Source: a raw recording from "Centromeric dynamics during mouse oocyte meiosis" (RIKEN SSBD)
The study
A collection of confocal time-lapses of mouse oocytes, made to study SUMO, PIAS SUMO ligases, Sgo2 and PP2A at centromeres, and centromeric cohesion, during meiosis.

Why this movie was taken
It is one recording of several oocytes expressing mNeonGreen-PIAS1(dn)-CENP-C; others in the set express mNeonGreen-CENP-C without the ligase, presumably as the control. PIAS1(dn) is the dominant-negative C350S form of this SUMO ligase; the fusion to CENP-C, a centromere protein, is presumably meant to place it at centromeres. Green is the fusion; magenta is H2B-mCherry (chromosomes). There is a single fluorescence panel and no transmitted light. Each frame is a maximum projection of 10 planes 2.7 µm apart, so depth is lost and overlapping objects merge. The field is 30 µm (0.068 µm per pixel). There are 45 frames, about 20.1 min apart, from 0 to 882.5 min; one is missing and black. The meiotic stage at the first frame and any drug or treatment times are not recorded. Whole-field jumps are probably microscope re-centring. Images are smoothed, gamma 0.8, with fixed contrast per channel for this movie alone, so a weak channel may show mostly background; bleaching is uncorrected.

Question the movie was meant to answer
In an oocyte expressing this fusion, how do the chromosomes behave over time, and where and when is the green fusion seen relative to them?

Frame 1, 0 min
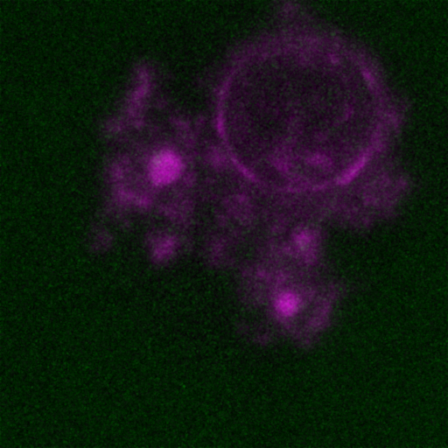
A mouse oocyte carries 20 bivalents, pairs of homologous chromosomes joined by crossovers and sister cohesion. Before meiosis resumes they lie decondensed in a large nucleus, the germinal vesicle. On resumption, chromosomes normally condense, the envelope breaks down and a spindle aligns the bivalents. Separase then cleaves arm cohesin so homologues part, while Sgo2–PP2A protects centromeric cohesin to keep sisters together until meiosis II. Fusing catalytically dead PIAS1 to CENP-C presumably places it at centromeres, where it may interfere with local SUMOylation; this movie asks how the chromosomes then behave.

The oocyte now appears to be in prophase I, at the germinal vesicle stage. H2B-mCherry marks a chromatin rim around a dark sphere about 11 µm wide, most likely the nucleolus, with diffuse chromatin extending beyond it and no separate condensed bivalents. This resembles the "surrounded nucleolus" arrangement, which in other studies marks fully grown, largely transcriptionally silent oocytes. The compact bright bodies, about 2 µm across, are probably chromocentres, where pericentromeric heterochromatin clusters.

The fusion forms no clear centromeric foci, only a faint trace over the brightest chromocentres. Its diffuse signal is about a quarter lower over the nucleus than in the surrounding cytoplasm, so most of the protein is probably held outside the envelope, although autofluorescence may contribute. Other oocytes of this set that express CENP-C alone already show bright centromeric foci at this stage, so the added PIAS1 probably changes how the fusion enters the nucleus or loads.

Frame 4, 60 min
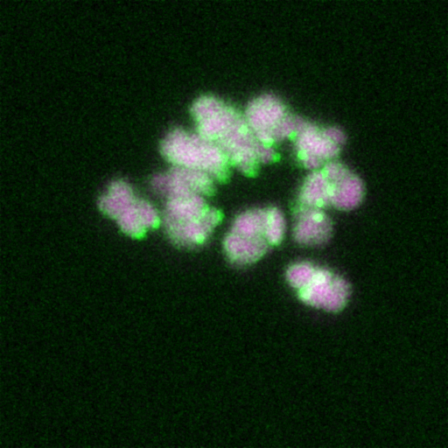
The oocyte has resumed meiosis and entered prometaphase I. Chromatin still rimmed the nucleolus at 20 min, but by 40 min that rim was gone and H2B-mCherry marked condensing chromosomes, so germinal vesicle breakdown probably fell in between (the envelope is unlabelled). By 60 min condensin-driven compaction has probably sharpened them into stout bodies, some separate and others overlapping.

The fusion appeared just as abruptly at 40 min, in two places at once: as discrete, often paired foci, consistent with CENP-C-directed centromere loading, and as a coat over whole chromosomes. The coat strengthens further by 60 min, by about a quarter relative to H2B. Envelope breakdown probably released a cytoplasmic pool onto chromatin; new translation could add to it. Arm binding might reflect saturated centromeric sites, or chromatin affinity of PIAS1 or of CENP-C itself, since CENP-C alone also coats arms early in another oocyte of this set.

Most chromosomes now form a ring around a gap about 5 µm wide, with many foci facing inward. In other mouse oocyte studies, such a prometaphase belt surrounds the forming spindle, which is unlabelled here. Two outliers have not joined the ring.

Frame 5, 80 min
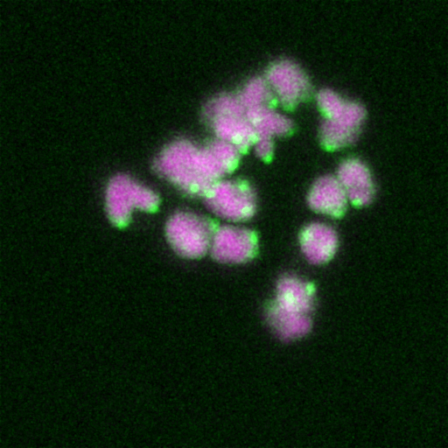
The bivalents are still in prometaphase I, now more compact and better resolved as separate bodies, and the fusion is becoming more restricted to centromeres. The chromosome-wide coat has begun to fade, to roughly two-thirds of its 60 min level relative to H2B, while terminal foci persist. Bleaching alone would not readily spare the foci, so arm-bound protein has probably started to dissociate, perhaps as rising Cdk1 activity weakens its chromatin binding. This makes simple saturation of centromeric sites a less likely cause of the coat, unless the total pool also fell.

One outlying bivalent now forms a V with a focus at each tip, as expected for telocentric homologues joined away from their centromeres, probably by a distal chiasma. Homologues thus appear still linked here.

The ring has loosened into an elongated arrangement around a gap roughly 4 by 10 µm, perhaps because the unlabelled spindle is growing or the belt has rotated. Many foci still face inward, but there is no metaphase plate, and both outliers remain outside.

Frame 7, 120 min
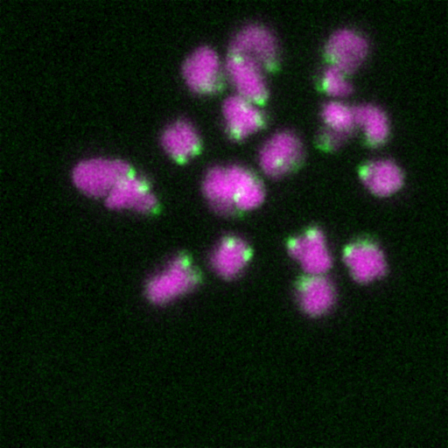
The oocyte is still in prometaphase I, and its bivalents have dispersed from a crowded belt into about 15 to 18 resolvable bodies, with overlap preventing a full count. The array widened from about 17 to 22 µm, and two bodies now lie inside or, in projection, across the former gap.

The bivalents are strikingly oriented. Many carry both foci on the same side, facing the middle of the array, with arms pointing outward. Homologous centromeres are therefore not yet stretched toward opposite poles. In other mouse oocyte studies, bivalents become individualised on the surface of a growing microtubule ball, and chromokinesins push arms outward. The same forces probably act here, although microtubules are unlabelled. The earlier outliers no longer stand apart from this wider array.

The fusion's arm coat keeps draining away: relative to H2B it fell to a little over a third of its 60 min level by 100 min and to about a quarter now, leaving terminal foci as the dominant signal. Paired foci on shared, compact bodies suggest that homologues remain linked.

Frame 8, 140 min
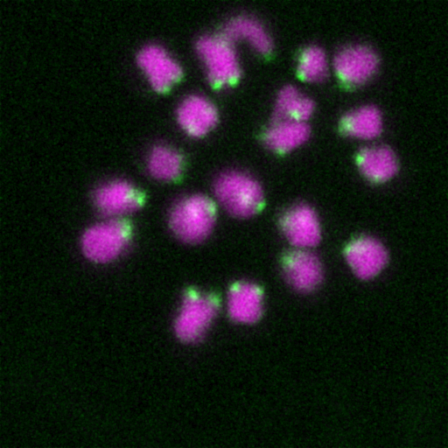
The oocyte is still in prometaphase I, but it has now individualised its bivalents almost completely. About 20 bodies can be distinguished, although two pairs still touch or overlap. That matches the mouse complement of 20 bivalents. Together with the paired fusion foci on many single bodies, it argues that chiasmata and arm cohesin still hold the homologues together, since widespread premature separation would give more bodies.

The chromosomes spread mainly by becoming more evenly spaced; the array is now about 22 µm across in both directions, having grown only in its formerly shorter one. Expansion has therefore slowed but not stopped, perhaps because the unlabelled microtubule ball is nearing a limiting size.

Homologous centromeres still sit side by side at the inner end of many bivalents, roughly 1–1.6 µm apart, so bipolar tension has not been established. In other mouse oocytes, stable biorientation takes hours, so this is not evidence of a defect. The fusion is mainly centromeric, and the remnant on arms is still fading.

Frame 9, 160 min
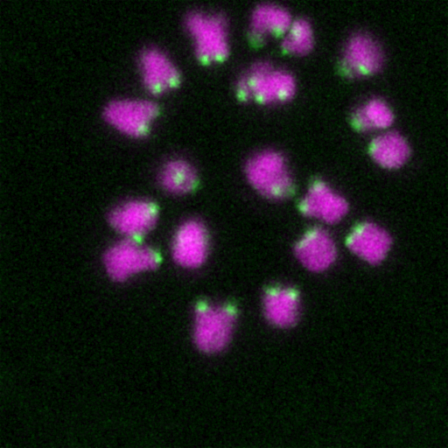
The oocyte is still in prometaphase I, and its bivalents are rearranging rather than aligning. The array is still spreading slowly, to about 21 by 23.5 µm, so outward pushing has not yet been fully balanced. Two bivalents that were neighbours near its middle now appear about 7 µm apart instead of 3.5 µm, if matched correctly, which leaves the centre emptier. Motors and still-unstable kinetochore–microtubule attachments probably drive these local moves, although microtubules are unlabelled.

Some homologous centromeres may be starting to part. Two bivalents lying side by side, whose fusion foci were close-set or blurred, now show foci up to about 2 µm apart, and several others look triangular, with a focus at each inner corner. This could be early pulling or simply rotation into view. Most pairs still share the inward-facing end, so stable biorientation is not evident.

About 19 bodies are distinguishable; one carries four foci and is probably two overlapping bivalents, so there is no sign that homologues have separated. The fusion remains mainly centromeric.

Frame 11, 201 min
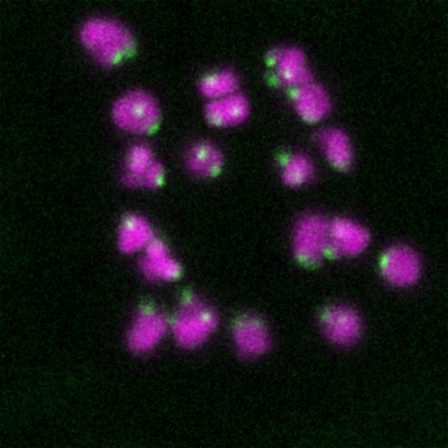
The oocyte is still in prometaphase I, but its bivalents are beginning to lose their uniform side-on orientation, as if kinetochores were testing new attachments. One bivalent now carries fusion foci near opposite ends, about 2 µm apart, and others show one focus on the inner edge and another over the body. Some bivalents, such as the most outlying one, still keep both foci side by side facing inward. This mixture fits early, asynchronous attempts at biorientation, although rotation alone could produce it.

The bivalents have also regrouped, many now touching neighbours in short files around an empty centre about 7–8 µm wide. The array remains about 23 µm across, with no plate. The missing time point makes individual matching unsafe.

About 19 bodies are distinguishable, so there is still no sign that homologues have separated. The fusion remains centromeric, but many foci look dimmer and blurrier. Bleaching, tilting between the widely spaced planes or partial loss of the protein could explain this.

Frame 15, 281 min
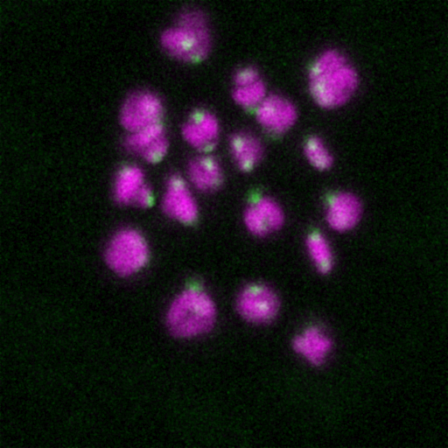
The oocyte remains in prometaphase I, but some bivalents now look bioriented, probably because the unlabelled microtubule ball is becoming a bipolar spindle. Several, mostly in the inner and right-hand parts of the array, have stretched and carry fusion foci near opposite ends, about 1.5–2.7 µm apart. Their long axes run roughly parallel, and two slender ones kept this form from 261 to 281 min. A shared, lasting direction favours tension along a common spindle axis over chance rotation, strengthening the earlier hint at 201 min.

Bivalents have also entered the empty centre, and after 241 min the array narrowed from about 23 to 17 µm while its other dimension stayed near 24 µm. Inward transport or spindle reshaping could do this, although rotation of the whole array could contribute. Many outer bivalents remain rounded, some with centromeres facing inward, and there is no plate.

About 19–20 bodies suggest that homologues are still joined, as tension requires. The fusion remains centromeric.

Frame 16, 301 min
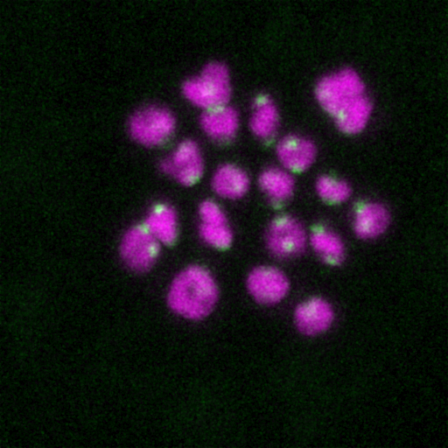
The oocyte is still in prometaphase I, but its bivalents are gathering inward along the direction in which homologous centromeres are being pulled apart. The array shortened from about 24 to 18.5 µm on that axis, as bodies at both ends moved toward the middle, while its width stayed near 17–18 µm. This selective shortening fits early congression toward a spindle equator, although tilting of the array in depth could mimic it and the spindle is unlabelled.

More bivalents now look bioriented. Roughly six or more carry fusion foci on opposite sides, about 1.6–2.9 µm apart, along broadly similar axes. One slender bivalent kept this arrangement from 281 min, but its likely former companion has become squatter, with foci across its short side, so some attachments probably remain unstable. At least two outer bivalents still hold both foci on one side, and there is no plate.

About 19–20 bodies remain, so homologues still appear joined. The fusion stays centromeric.

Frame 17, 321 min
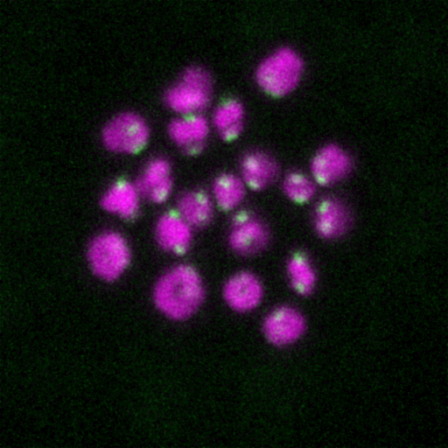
The oocyte is still in prometaphase I, but kinetochore orientation is becoming coordinated, probably around a bipolar spindle, which is unlabelled. About a dozen bivalents now carry two resolved fusion foci, roughly 1.2–2.4 µm apart and strung along nearly the same axis, against six or more at 301 min. Some are stretched between the foci, as expected under tension. Others hold both foci on one flank with the arms bulging away, yet that pair also follows the axis. These may lie beside the spindle, with centromeres toward it and arms pushed outward, so a same-side pair need not mean unoriented homologues.

Congression is incomplete. About ten bivalents lie in a central band roughly 5 µm deep, but rounded ones remain toward both ends. The array has lengthened again to about 20 µm, so its shortening at 301 min was not steady congression.

The large outlying mass has probably resolved into two bivalents, giving about 20 bodies and no sign of homologue separation. The fusion remains centromeric.

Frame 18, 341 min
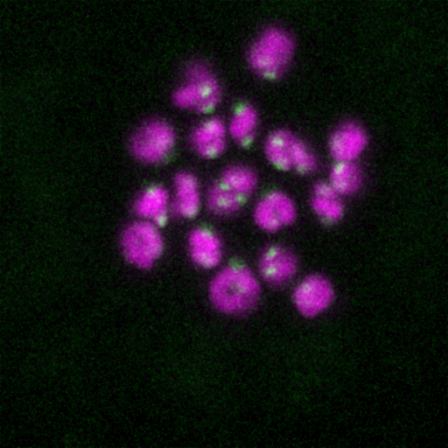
The oocyte is still in prometaphase I. It has kept the shared orientation of its kinetochores but gained little in congression, as if attachments were being held while the array turns. Outlying bivalents keep roughly their order, but those at one end shifted one way, those at the other shifted the opposite way, and those on one flank moved lengthwise. This suggests a modest rotation, perhaps of the whole unlabelled spindle.

About eight to ten bivalents still carry paired fusion foci near the earlier common axis. A slender one toward the upper end keeps its foci about 2.4 µm apart, consistent with stable tension. The array stays about 20 µm long, with bivalents lagging at both ends and no plate. Two overlap in its centre.

A large lagging bivalent shows a hole at both times, perhaps a ring joined by two chiasmata; a fusion focus now marks its inner edge, facing the array.

About 20 bodies remain, with no sign that homologues have separated, and the fusion stays centromeric.

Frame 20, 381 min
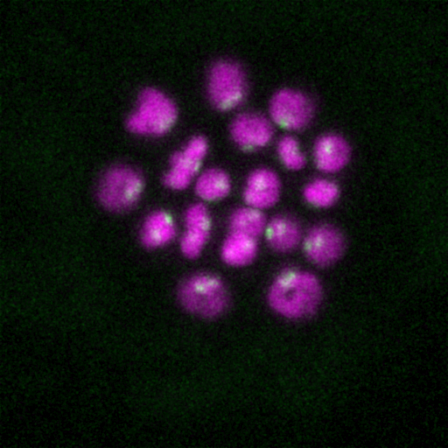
The oocyte is still in prometaphase I, and its whole chromosome array has probably tilted, so that the unlabelled spindle is now seen closer to end-on. At 361 min many bivalents still carried fusion foci along the earlier common axis, one pair about 2.2 µm apart. By 381 min that shared axis had nearly vanished, and most outer bivalents show close-set or merged foci facing inward, with arms outward, in a near-circular rosette about 17 µm wide.

Such a coordinated change within 20 min is easier to explain by tilt than by many kinetochores detaching separately, but a real loss of biorientation cannot be excluded. The array's shortening came earlier: it went from about 20 to 17.5 µm by 361 min, while the foci still lay along the common axis, and hardly changed afterwards. That makes some real gathering toward the middle plausible, although partial tilt could already have contributed.

The ring-like bivalent, recognisable by its hole, moved about 4 µm since 341 min, consistent with continued turning. About 19 bodies remain, two of them overlapping near the middle, so homologues still appear joined. The fusion remains centromeric.

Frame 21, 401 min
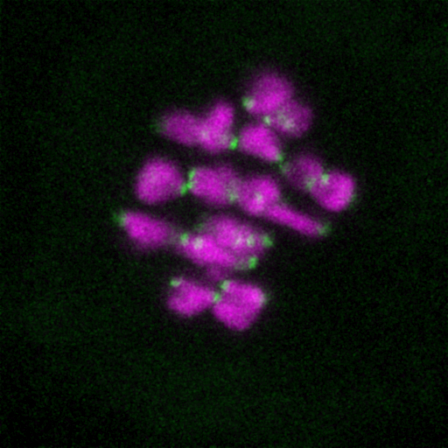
The oocyte is in later prometaphase I, with many bivalents now clearly bioriented and stretched along one shared axis. The fusion marks opposite ends of several elongated bodies, with paired foci roughly 3 µm apart against about 2.9 µm at most before, and some foci protrude beyond the H2B edge, as expected when kinetochores pull centromeres outward. So many oriented pairs would be hard to establish from scratch in 20 min. The array has more likely swung back toward a side-on view, supporting tilt over attachment loss at 381 min, although real new tension may contribute.

Congression remains incomplete: bivalents lie two or three abreast in rows along the pulling axis, spread over about 16 µm, instead of forming one plate. Foci of neighbouring bivalents nearly touch end to end, and a few rounder bodies lack a clear opposite pair. About 15–17 bodies can be resolved, with overlap hiding others, so nothing suggests that homologues have separated. Brighter-looking foci probably reflect less overlap with chromatin or better focus; the fusion remains centromeric.

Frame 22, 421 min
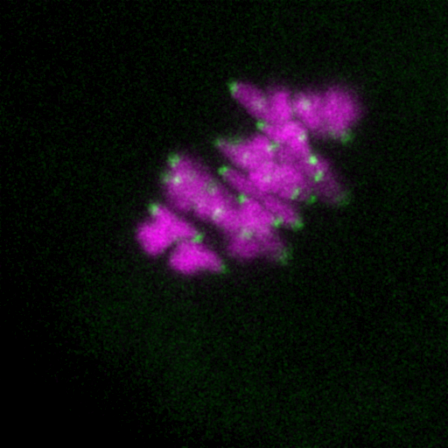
The oocyte has reached late prometaphase I, as its bioriented bivalents gather into a broad, oblique plate. Along the pulling axis the array shortened from about 16 to 11 µm, while its width stayed near 17 µm. Tilt alone would also have brought paired foci together, yet several likely homologous pairs remain about 3–3.5 µm apart, so real congression is the better explanation. Motors and balanced microtubule pulling probably drive it.

Centromeres increasingly occupy the plate's two faces, with fusion foci often sitting beyond the H2B edge, as expected under tension. The shared axis turned by roughly 20°, probably with the unlabelled spindle.

Alignment is incomplete. Foci also lie inside the plate, where some bivalents still seem to sit end to end, and one at the lower end holds both foci on its inner flank, with its arms bulging outward. Overlap prevents a count, but no gap divides the chromosomes, so anaphase has not begun. The fusion remains centromeric.

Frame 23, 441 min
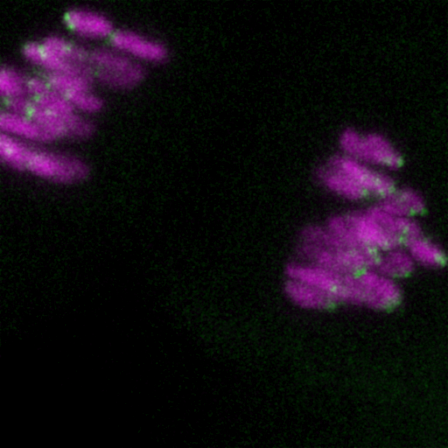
The oocyte has entered anaphase I: homologous chromosomes have parted into two sets, now centred roughly 20–23 µm apart with no visible chromatin bridge or laggard in the clear gap. The near-clean split implies that separase has cleaved arm cohesin and resolved the chiasmata, after APC/C activation destroyed securin and cyclin B (known from other work). Onset fell between 421 and 441 min, about 6.5–7 h after probable envelope breakdown, so the fusion did not block it here. Any final alignment was missed.

Division of the cytoplasm has apparently begun as well. Diffuse cytoplasmic signal drops to about a quarter in a band midway between the two sets, as expected for a furrow cutting off the first polar body.

Centromeres lead. Fusion foci lie mostly toward the poleward side of each set while arms trail inward, some up to about 5–6 µm long, as expected when kinetochores pull and arms drag. Several chromosomes carry two close foci at their leading end, under 1 µm apart, probably sister centromeres still held together. This suggests centromeric cohesion survived for at least these, although overlap and the clipped set prevent a count.

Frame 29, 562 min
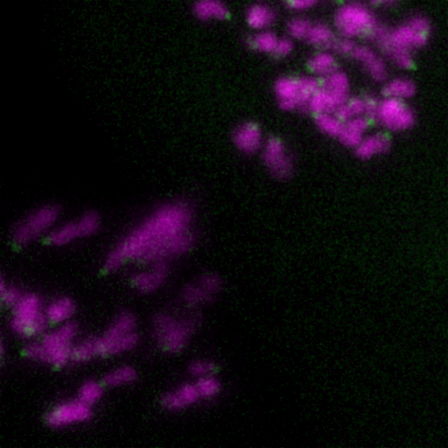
The oocyte has left anaphase I and now holds two groups of condensed chromosomes, neither aligned on a meiosis II plate. The sets moved on to about 29 µm apart by 501 min, each still clustered, then both loosened abruptly at about 521 min into separate bodies. Spreading brought their nearest members within about 3 µm at 542 min and 5 µm at 562 min, in projection. Condensation persisted, consistent with passage into meiosis II without an interphase.

A dark band separates two cytoplasmic regions by 501 min, so division of the cytoplasm has probably finished. Signal around the lower set falls to about a third by 562 min while that around the other set holds, so the lower one probably lies in the polar body, which may be leaking.

The fusion's arm signal, relative to H2B, roughly doubled from 421 to 481–501 min and collapsed by 521 min. That timing fits low Cdk1 activity after anaphase followed by its return, though crowded chromatin may exaggerate it. Focus brightness also dropped by about 40% at 521 min, too abruptly for steady bleaching; sister centromeres drawing apart, or protein loss, could explain it.

Some chromosomes near 501 min still look like dyads with joined sister centromeres. By 562 min, some slender rods show one terminal focus, perhaps separated chromatids or dyads seen edge-on.

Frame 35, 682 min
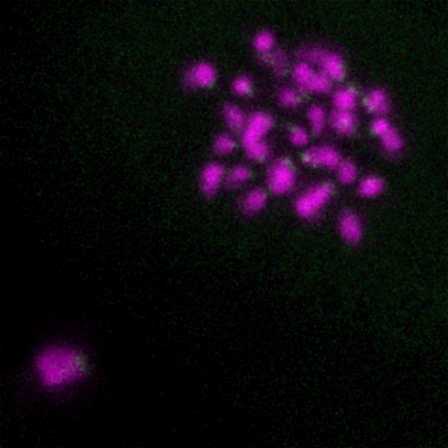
The oocyte keeps its chromosomes condensed after meiosis I, but the set still in view scatters instead of forming a metaphase II plate. This set had a crowded core with outliers at 602 min. It opened from about 622 min, and by 682 min had spread evenly over roughly 15 µm. It lies in the brighter cytoplasm, so it is probably the set kept by the oocyte.

About 25–28 bodies are now distinguishable, more than the 20 dyads expected of one complete set. Many are small, about 1.3–2 µm, and several carry only one visible focus. This favours premature separation of at least some sister chromatids, perhaps through lost centromeric cohesion. Lone chromatids could not biorient, which would explain the failed plate. Lobes of single dyads could still inflate the count. Mixing with the other set is less likely, because the two stayed at least about 9 µm apart from 602 min, although they had come closer before.

Several peripheral bodies point their foci inward, resembling prometaphase I and suggesting a central microtubule array, unlabelled here. The other set is slipping out of view; rods with foci were still visible there at 662 min, so the single mass about 3 µm wide at 682 min is only its nearest part. The foci stay centromeric but are fainter.

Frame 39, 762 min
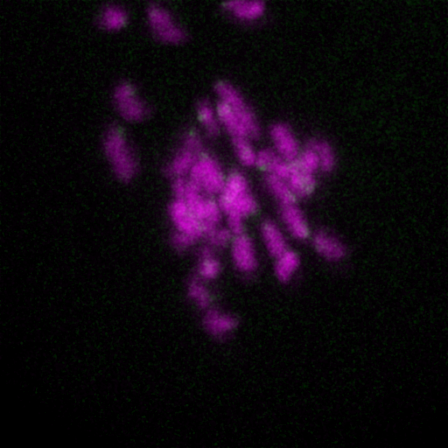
The oocyte now holds a crowded array of condensed chromosomes that share an orientation but form no plate, suggesting attachment to a common spindle (unlabelled). At 702 min the followed set was still scattered. By 742 min a crowded array about 11 µm wide was in view, and at 762 min its slender rods lie nearly parallel with stragglers beyond both ends. Fusion foci sit at opposite ends on different rods, and two upper stragglers carry theirs facing away from the array, as if pulled toward one pole. Unpaired chromatids could behave this way, but so could dyads in late prometaphase II.

Which set this is remains uncertain. At 722 min the scattered set was largely out of focus, while a dense mass with individual chromosomes and foci lay at the field edge before the view shifted. At 742 min the array lies beside the brightest cytoplasm, in a dimmer part, which could mean another compartment or another depth. The dense mass, or a mixture, could therefore be the present array, so its more than 20 apparent bodies do not prove sister separation. The fusion remains faint and centromeric.

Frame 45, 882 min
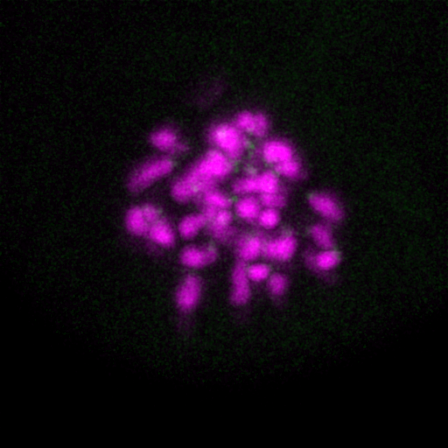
The oocyte still has condensed chromosomes with no lasting meiosis II plate, more than 7 h after anaphase I. An oocyte of this set expressing CENP-C alone had gathered about 20 bodies into a compact, orderly array by comparable times. The parallel rods of 762 min kept their direction at 782 min, then became a disordered array. A gap about 2–3 µm wide opened across it at 862 min but had closed by 882 min, so this was not anaphase II. Continual reshuffling suggests unstable or unbalanced attachments to unlabelled microtubules, although rotation contributes.

About 25–30 compact bodies now spread over roughly 15 µm, with many peripheral fusion foci facing inward. Exceeding 20 again favours premature sister separation, but split lobes or mixed sets could inflate the count, and single oocytes cannot assign a cause to PIAS1(dn).

Faint diffuse signal ends along a smooth curve below the array, probably a cell cortex. Its radius is about 19 µm, roughly half that of a whole mouse oocyte, so it could be a large polar body or an oocyte imaged away from its equator. It does not settle which compartment these chromosomes are in. The fusion remains centromeric; its foci are weak but no dimmer than at 682 min.

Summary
A mouse oocyte must separate homologues in meiosis I while centromeric cohesion keeps sisters together. This oocyte began in prophase I, its chromatin surrounding the nucleolus. Envelope breakdown probably fell between 20 and 40 min. Chromosomes condensed, formed a belt by 60 min and spread into about 20 bivalents by 140 min, with many paired centromeres facing inward. From about 281 min, homologous centromeres increasingly lay on opposite sides, stretched along a common axis, consistent with a bipolar spindle forming (unlabelled). Bivalents gathered into a broad, imperfect plate by 421 min. By 441 min, homologues had parted cleanly, implying arm cohesin cleavage, with centromeres leading, arms trailing and a probable furrow between the sets. Chromosomes stayed condensed but loosened abruptly at about 521 min and then scattered. At 662–682 min the set probably kept by the oocyte showed about 25–28 bodies. A partly ordered array at 762 min did not last, and at 882 min about 25–30 bodies remained unaligned, suggesting unstable attachments and possibly premature sister separation. The identity of the set seen from 742 min is uncertain because the field shifted.

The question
The movie answers this partly. The fusion shows no clear foci before envelope breakdown, when its diffuse signal is lower over the nucleus than in the cytoplasm. At 40 min it appears at centromeres and over chromosome arms together. The arm coat peaks at 60 min and drains gradually, to about a quarter by 120 min and a tenth by 281 min, while foci persist; it rises modestly again at 441–501 min. The fusion marks inward-facing ends at 160 min, opposite ends of bivalents at 321–401 min and leading ends at 441 min. Foci dim sharply at 521 min and stay weak but visible to the end. Homologues separated despite the fusion (421–441 min), but no lasting meiosis II plate formed (562–882 min). Premature sister separation is plausible, not proven, because bodies overlap and late sets may mix. A CENP-C-only oocyte of the same set kept about 20 bodies in a compact array at comparable times, but single oocytes cannot assign the cause to PIAS1(dn).

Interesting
1. The fusion coated arms at 40–60 min, left them over the next hours and partly returned after anaphase onset, before falling again by 521 min. CENP-C-only oocytes show a similar early coat and return, so CENP-C itself may bind arms when Cdk1 activity is low. I am confident of the early change, less of the return and its cause. Compare CENP-C alone, PIAS1(dn) alone and Cdk1 inhibition, measuring total protein.

2. Close double foci and V-shaped chromosomes at 441–501 min suggest that at least some sisters stayed joined through anaphase I, whereas later bodies exceed 20 and often showed one focus. Centromeric cohesion may fail after anaphase I rather than during it, perhaps near the loosening at 521 min. Confidence is low to moderate. Track complete sets in 3D, make chromosome spreads at both stages, and stain Rec8, Sgo2 and PP2A; test Rec8 cleavage mutants.

3. At 421 min the plate was still imperfect, yet homologues were over 20 µm apart by 441 min. The oocyte's spindle checkpoint may have tolerated incomplete alignment; other work finds its response to a few misaligned bivalents weak (PMC3898714). Confidence is low, because final alignment could fit between frames. Image every 1–2 min with Mad2 and securin reporters, beside controls.

